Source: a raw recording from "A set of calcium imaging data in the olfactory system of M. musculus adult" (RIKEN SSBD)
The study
In vivo two-photon GCaMP imaging of the adult mouse olfactory system (sensory neurons, their axon terminals in glomeruli, mitral/tufted cells), comparing activity during nasal airflow and during odors at several dilutions.

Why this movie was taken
One trial of many, not chosen for its content. The mouse is tracheotomized, with artificial sniffing at one cycle per 0.6 s (inferred). GCaMP3 is imaged in olfactory bulb mitral/tufted cells, probably dendrites in glomeruli (inferred). Odor: valeraldehyde 1:100 (inferred from a file label) for 12 s. Stimulus times were not recorded; onset near 55 s is inferred from sampled trials of the series, so the end would be near 67 s. Both panels show the same 211 x 32 µm strip, 0.66 µm per pixel after 3x enlargement. Top: fluorescence, gray, lightly smoothed. Bottom: dF/F against the 48-53 s mean, 4 µm blur: black no change, red +30%, yellow +80%, white +150% or more, blue -25%, cyan -50%. Frames are 0.103 s apart, each the mean of 3 scans, from 48.0 to 75.9 s of an 81 s recording. Detector offset, motion and bleaching are uncorrected, so drift can mimic signal.

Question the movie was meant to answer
Does fluorescence change around the odor exposure or with the sniff cycle, and if so where, when and in which direction?

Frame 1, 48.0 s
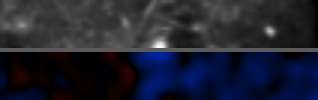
Mitral and tufted cells, the output neurons of the olfactory bulb, are at rest here before the inferred odor onset near 55 s. Each usually sends one apical dendrite into a single glomerulus, where its tuft receives glutamate from the axons of sensory neurons expressing one receptor type, while periglomerular and short-axon cells inhibit or gate that input. Depolarization admits calcium, which brightens GCaMP3. The diffuse, grainy signal is probably neuropil of intermingled tufts; the thin oblique process looks like a dendrite, and the few compact bright spots may be cell bodies or thick dendrites cut in cross-section. The dark gaps could be vessels or unlabelled cells.

The tracheotomy separates nasal airflow from breathing, so each artificial sniff can drive sensory neurons mechanically as well as carry odor. Valeraldehyde should excite some glomeruli, and lateral inhibition could suppress others.

No strong response is present now. The neuropil on one side of the oblique process sits near its baseline mean, with faint positive patches, while from that process across the dimmer tissue calcium signal is modestly below it. That split might mark glomeruli at a low point of the sniff cycle, but one frame cannot separate this from noise, motion or drift.

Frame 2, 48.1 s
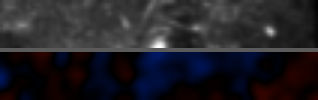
The mitral and tufted cells stay at rest, and no calcium response to a stimulus is visible. In 0.1 s, about a sixth of the inferred sniff cycle, the dim neuropil beyond the dark gaps moves from modestly below its mean to near or slightly above it, most clearly around the isolated bright spot and past it. The tissue beside the oblique process stays low, though less so, and the patches on the other side simply rearrange. The split described at 48.0 s has therefore weakened, but this does not decide whether it marks a border between glomeruli: a region that follows the sniff would pass through its mean twice per cycle.

GCaMP3 can begin to brighten within about 100 ms of calcium entry, so a weak sniff-driven input to the dim region is possible. But its baseline is low, so a few photons or slight tissue movement would give the same fractional change, and the compact bright spots barely change. Sniff coupling would need this rise to return about every 0.6 s in the same place.

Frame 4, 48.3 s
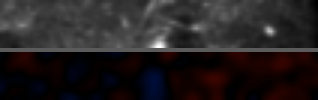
The mitral and tufted cells remain unstimulated by odor, but the weak calcium rise in the dim neuropil beyond the dark gaps has continued. Within 0.2 s its middle part, still at or below its mean at 48.1 s, moves modestly above it, and the raised tissue now reaches from the gaps to the far end. Neuropil on the brighter side of the oblique process keeps rearranging in small patches near its mean.

A rise spread over many neighbouring processes for about 0.3 s is less like independent photon noise, and would suit the rising half of a 0.6 s sniff cycle, with airflow probably driving sensory axons onto these tufts. A small detector offset change would also favour dim tissue, however, and focus could shift. The bright profile at the edge, probably a cell body, stays slightly low along its flank, perhaps through movement.

Sniff coupling predicts a fall here over the next 0.3 s.

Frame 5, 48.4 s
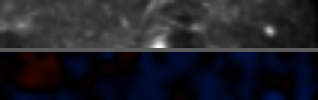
The mitral and tufted cells still show no clear calcium response, and the weak rise in the dim neuropil has ended: within 0.1 s most of that tissue goes from about 2 to 3% above its mean to about 3% below it. The sniff hypothesis predicted a fall. This one is quick for GCaMP3, since calcium sensors of that generation dim at about 1 to 5 per second [PMC4630588], but a swing so small is close to the scatter of single frames, so its speed cannot decide the matter. A uniform drop in detector offset should show most in the darkest tissue, yet the lower dark gap falls by less than the tufts beside it. A focus shift remains possible. One rise and fall is weak evidence for sniff input until it repeats.

On the brighter side of the oblique process, neuropil near the far bright spot rises slightly in a patch about 25 µm wide. A few neighbouring tufts could be receiving input together, but the patch must persist or recur to count. The compact bright profiles hold their position and brightness.

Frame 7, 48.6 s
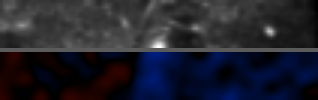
The mitral and tufted cells are still without a strong calcium response, but the divide at the oblique process has returned about 0.6 s after 48.0 s, one inferred sniff cycle. Calcium signal around that process and the bright profile beside it sinks further below its mean over 0.2 s, to about -9%, while just across the boundary a small patch of neuropil rises slightly. Tufts on the two sides may belong to glomeruli at different sniff phases, the low side relaxing between airflow pulses or being held down by periglomerular inhibition.

The sharp border argues further against a uniform offset shift. A small tilt or focus shift, perhaps from pulsation, could still produce it; the compact profiles hold their position, limiting sideways drift. The patch near the far bright spot broke up, so it was probably noise. One recurrence is suggestive only; sniff coupling predicts the dim side rising again over about 0.3 s.

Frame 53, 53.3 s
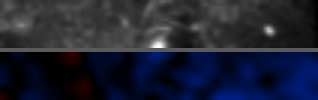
The mitral and tufted cells are still in their pre-odor state, but their weak fluctuation has become a regular cycle. Since 48.6 s the tufts across the dark gaps and the tissue around the oblique process have peaked about every 0.6 s, swinging roughly 6 to 7% either side of the mean. In the latest cycle this tissue is low at 52.7 to 52.8 s, rises by 53.0 s, most strongly in the curved processes beside the large bright profile, then fades by 53.2 s and is low again at 53.3 s.

Airflow-driven input from sensory axons predicts this: in other work sensory neurons and mitral and tufted cells follow the sniff even without odor [PMC7378796]. Neuropil on the brighter side swings only 1 to 2% and leads the dim side by about 0.15 s, a quarter cycle, so the two sides differ in both strength and timing, though not in strict opposition as I suggested at 48.6 s. Compact profiles show no matching sideways movement larger than about 0.1 µm. Movement in depth remains possible. No sustained change has built up.

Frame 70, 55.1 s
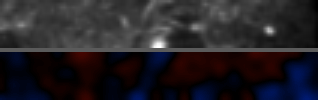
The mitral and tufted cells show no distinct odor response by the inferred onset near 55 s, which is expected if odor has yet to reach the epithelium or GCaMP3 lags the first spikes. The 0.6 s fluctuation continues: neuropil on the brighter side of the oblique process rises to about +5% by 54.7 s while the dim side is near -9%, then the dim side rises through 54.9 s as the other fades. By 55.1 s the dim side's far end and lower tissue are low again.

The brighter side therefore leads by about 0.2 s here, in line with the lead seen up to 53.3 s. Airflow could drive glomeruli at different sniff phases. Tilting tissue could also make a rise sweep across the strip. Added background light fits less well: it should lift every structure by the same amount of light, but the isolated bright profile and the dark gaps swing by only about a quarter as much light as the tufts around them. Odor should add a localized rise that outlasts this cycle.

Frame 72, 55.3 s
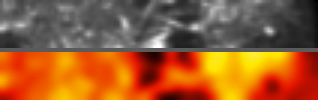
Many mitral and tufted cell dendrites take up calcium together, in what is probably the start of the odor response. GCaMP3 signal leaves its mean after 55.1 s, reaches about +20% on both sides of the oblique process at 55.2 s and roughly +50 to +80% at 55.3 s, far above the earlier fluctuations. The rise begins on the upstroke of the cycle due to peak near 55.5 s, so the first odor-laden sniff probably falls on the existing airflow beat. Valeraldehyde at this strength probably recruits several receptor types, so sensory axons could release glutamate onto many tufts within one sniff, opening voltage-gated calcium channels. Tissue around the oblique process starts later: still at its mean at 55.2 s, it is near +15% at 55.3 s.

Calcium in labelled membrane explains this better than a background shift: fine processes sharpen, including one running to the bright profile beside the lower dark gap, while that gap changes least. The dim side's larger fractional rise partly reflects its low baseline.

The isolated bright profile gains about 15 to 25%, an amount of light no greater than in nearby neuropil, so it may be collecting neighbours' light rather than responding itself. Odor drive should outlast this sniff.

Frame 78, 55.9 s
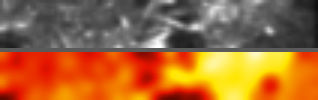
The mitral and tufted cells are now in a full odor response that outlasts the first sniff and probably follows the airflow cycle. On the brighter side of the oblique process, tufts peak first, near 55.4 s at about +50 to +60%, then lose roughly half of that by 55.8 s. Across the dark gaps, tufts climb until 55.5 s, locally to about +150%, and keep about two thirds of it. Both sides rise again at 55.9 s, about 0.6 s after the response began, as a second sniff delivering odor would predict. The first peak across the gaps falls where the pre-odor rhythm was due to peak.

The two regions probably belong to glomeruli with different receptor input: one driven briefly and perhaps curtailed by periglomerular inhibition, the other driven more strongly or longer, so that GCaMP3 signal accumulates between sniffs. The lower dark gap gains only about 20%, against an offset shift. The isolated bright profile reaches about +20 to +35%, still no more light than nearby neuropil adds, so its own calcium response stays uncertain.

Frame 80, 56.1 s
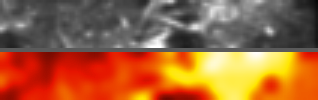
The odor response now separates into a sustained and a transient part. Across the dark gaps, tufts gain calcium signal through the second pulse, locally to about +150% at 56.0 s, and hold nearly all of it at 56.1 s. On the brighter side of the oblique process, neuropil stays near +40% until 56.0 s, then drops within 0.1 s to roughly +30%, most where it lies far from that process.

This side fell after the first pulse too, so its glomerular input is probably brief within each sniff, while stronger or longer input lets calcium accumulate across the gaps. Periglomerular inhibition, which I suggested at 55.9 s, could stop further calcium entry and let the signal decay. The drop, about a quarter of the signal in 0.1 s, is within the range of GCaMP-type sensors, which dim at about 1 to 5 per second [PMC4630588]. It is several times larger than this side's pre-odor swings of 1 to 2%, so movement of the kind that might cause those swings would not account for it. The tissue right around the oblique process instead holds its signal, against a uniform offset shift.

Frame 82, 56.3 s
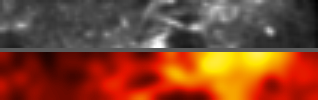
The mitral and tufted cells are relaxing between pulses as odor drive drops and calcium is cleared from their tufts. Within 0.2 s, neuropil on the brighter side of the oblique process falls from about +30% to +10 to +20%. Tufts across the dark gaps now decline too, slowly at first and then faster, from around +100% to roughly +60 to +90%. My 56.1 s division into sustained and transient parts was too sharp: both regions are pulsed, but the strongly driven one turns down later and keeps more signal, probably because more calcium remains to be cleared. Two patches there stay highest, likely the tufts with the strongest input.

A fine process on the brighter side fades in place while the compact profiles hold position, so lateral drift explains little. The strongly driven tufts lose about a third of their signal in 0.2 s, which GCaMP3 can report. The brighter side falls faster, near the sensor's limit, so a small focus change could add to it. If airflow sets the rhythm, both regions should rise again near 56.5 s.

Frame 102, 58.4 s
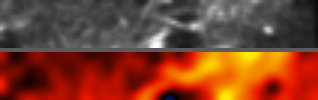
The mitral and tufted cells remain odor-driven about 3 s into the response, pulsing with each sniff on a falling floor. Across the dark gaps, tufts have peaked near 56.6, 57.2, 57.8 and 58.4 s, supporting the 0.6 s rhythm. Their average peak has dropped from above +120% to about +65%, with the strongest spots near +85%. Most of this loss lies in the level held between pulses, which sank from about +65% at 56.4 s to +30% at 58.2 s, while each sniff still adds about 30 to 40 points. Neuropil on the brighter side of the oblique process has lost most of its response, cycling between about +5 and +20%.

The drive per sniff to the strongly responding tufts has therefore weakened little. The sinking floor could be calcium from the first strong sniffs being cleared, with receptor adaptation or inhibition removing a sustained part of the input. On the brighter side, where the pulses themselves shrink, receptor adaptation, presynaptic inhibition or periglomerular inhibition could be weakening each sniff's drive.

Compact profiles have shifted by about a micrometre since 56.3 s, so the loss beside the large bright profile is probably movement. The weakly responding far end pulses too, so light from neighbours or a focus change may add to the swings.

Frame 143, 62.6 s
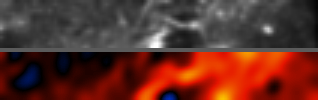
The mitral and tufted cells still follow the sniff rhythm with strong pulses, while the level they return to between sniffs keeps falling although the odor is probably still on. Across the dark gaps, tufts now average about +40 to +50% at each peak, against about +65% at 58.4 s, and peaks near 62.1 and 62.6 s preserve the roughly 0.6 s interval. Between them, at 62.4 s, they fall to about +10%, so little calcium signal now carries over. Each sniff nevertheless still adds about 30 to 40 points, nearly as much as at 57 s, so sensory input within each sniff has adapted little. What has gone is the sustained part, through calcium clearance, adaptation or inhibition; a slowly sinking baseline from drift would look similar.

Neuropil on the brighter side of the oblique process keeps only about +5 to +10% at each peak and returns to its mean between, with patches below it; inhibition could do this, but so could bleaching or focus drift. The loss beside the lower dark gap has deepened, which suggests displacement. The opposite flank of the large bright profile stays raised but pulses between about +25 and +50%, so it carries calcium signal as well as any displacement.

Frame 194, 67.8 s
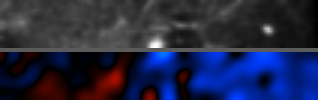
The mitral and tufted cells have just lost their odor response, as expected if valeraldehyde ended near the inferred 67 s. From 62.6 s the tufts across the dark gaps kept pulsing about every 0.6 s, each sniff still adding about 25 to 35 points, until a last peak near 66.9 s. No pulse follows. The signal crosses its pre-odor mean at 67.2 s and by 67.7 s settles about 16% below it, locally to about -25%. Altogether about twenty pulses accompanied the odor.

Airflow has probably not stopped, because tissue around the oblique process, though low, still rises slightly near 67.5 s when the next pulse was due. The undershoot could reflect sensory neurons left adapted, depressed terminals or lingering inhibition removing airflow-driven calcium that was part of the resting level. But dim tissue falls out to the far end while the isolated bright profile loses less than 10%, which also suits lost background light or a focus change. A fine oblique process among these tufts stands out as surrounding neuropil darkens.

The brighter side stays near its baseline with some raised patches, against uniform bleaching. The raised flank of the large bright profile drops from about +40% to +10% as the pulses end, so most of that gain was odor response; the remaining gain and the loss on the other flank are probably displacement.

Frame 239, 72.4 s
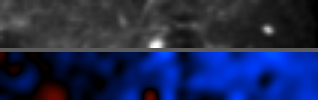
The mitral and tufted cells across the dark gaps have fallen nearly silent after the odor, while airflow apparently goes on. Their tufts still average about 15 to 20% under baseline nearly 5 s after the last note, and for the first 2 s their 0.6 s rhythm, about 6% before odor, is close to lost. Tissue around the oblique process keeps pulsing every 0.6 s at about 4% throughout, so airflow has not stopped. By 72 s a weak rhythm of about 3% has returned in the lower tufts and at the far end, but not clearly in the upper tufts, where the odor response was strongest.

A loss confined to the odor-driven tufts is hard to explain by tissue movement or an offset shift, and suggests that their airflow response is neural and was temporarily suppressed. Sensory neurons left adapted by the odor could do this; after 30 s odor exposures elsewhere, glomerular habituation was traced to the periphery [PMC4585128]. Lasting inhibition or terminal depression are alternatives. The lower mean may be the same loss of airflow-driven calcium, though slow drift could add.

On the brighter side of the oblique process, the raised patch beside a fine process has fallen from about +20% to baseline. A changed focal plane could explain it, since the fine process also looks different. This side as a whole stays within a few percent of its mean, against uniform bleaching.

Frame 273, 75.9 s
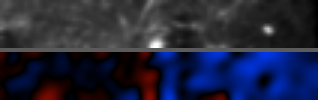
The mitral and tufted cells show no renewed odor response, but their airflow rhythm is recovering. Since 72.4 s the 0.6 s cycle in the lower tufts across the dark gaps and at the far end has grown to about 4%, roughly two thirds of its pre-odor size, while the upper tufts reach only about 2%. Neuropil on the brighter side of the oblique process rises a few percent above its mean by 75.6 s while tufts across the gaps are near their lowest. Over the next 0.2 s those tufts partly recover and the tissue around the oblique process returns to about its baseline, with local spots up to about +17%; by 75.9 s the brighter side has faded.

This order matches 54.7 to 54.9 s, before odor, so sniffing probably again stimulates sensory axons at the same phases. Purely mechanical tissue movement would not be expected to fade after odor and then rebuild in the odor-driven tufts.

The lower tufts have also climbed from about -17% to around -10%, as their rhythm returns, which suggests that part of the undershoot was suppressed airflow input. The upper tufts remain near -15%, so drift or longer suppression is still possible there.

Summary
Sensory axons sharing one receptor type converge on a glomerulus and excite the apical tufts of mitral and tufted cells; calcium entry brightens GCaMP3. From 48 to 55 s, tufts across the dark gaps and tissue around the oblique process cycled regularly every 0.6 s, by about 6 to 7%, as airflow-driven input would predict. Calcium signal rose abruptly from 55.2 s on both sides of the oblique process, and reached about +150% locally across the gaps. About twenty pulses followed at the sniff interval, on the pre-odor beat. The brighter side lost most of its response within 3 s. Across the gaps, the level held between pulses sank from above +60% to about +10%, while each sniff still added about 30 to 40 points.

After the last pulse at 66.9 s the signal fell within 0.8 s to about 16% below baseline, and the airflow rhythm there nearly vanished for about 2 s, then slowly returned. Three other trials of the same odor show the same sequence.

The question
Yes for both parts, with limits. Fluorescence clearly increases from about 55.2 to 67.1 s, matching the inferred 12 s odor, strongest across the dark gaps (55.9 s) and weaker on the brighter side. It then falls below baseline. It also follows the sniff cycle before, during and after odor. Before odor, tissue around the oblique process lags the lower tufts across the gaps by about 0.06 s, and the brighter side, swinging only 1 to 2%, leads them by about 0.16 s. Lateral movement at this rhythm is below about 0.1 µm, and the rhythm fades after odor in the odor-driven tufts while continuing around the oblique process. This favours neural airflow input over tissue movement, though focus change and absent stimulus and sniff records leave the cause inferred. None of the trials compared lacks odor.

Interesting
First, odor leaves a selective silence. At 69 s tufts across the gaps barely follow the sniff, while tissue around the oblique process still does; their rhythm rebuilds to about 4% in the lower tufts by 75 s. The loss is fairly certain, being seen in four trials. Adapted sensory neurons, depressed terminals or lasting inhibition could cause it; imaging the sensory terminals through the same period would separate input from bulb.

Second, odor changes timing as well as size. The brighter side leads the tufts across the gaps before odor but pulses almost in step with them during it, then leads again by 72 s and after. Its pre-odor swing is small, but the lead repeats in four trials. Airflow and odor may set different sniff phases for the same glomeruli; blank trials and several dilutions would test this.

Third, compact profiles shift by one to two micrometres soon after odor onset, in all four trials, and partly return after it ends, so random drift is unlikely. Blood volume or tissue swelling could do this, and part may be an effect of unevenly brightening neuropil. The fine processes between the gaps keep a faint residue until about 71.5 s, in three trials of four; this could be lingering calcium or another process brought into focus. A calcium-insensitive red marker would decide.

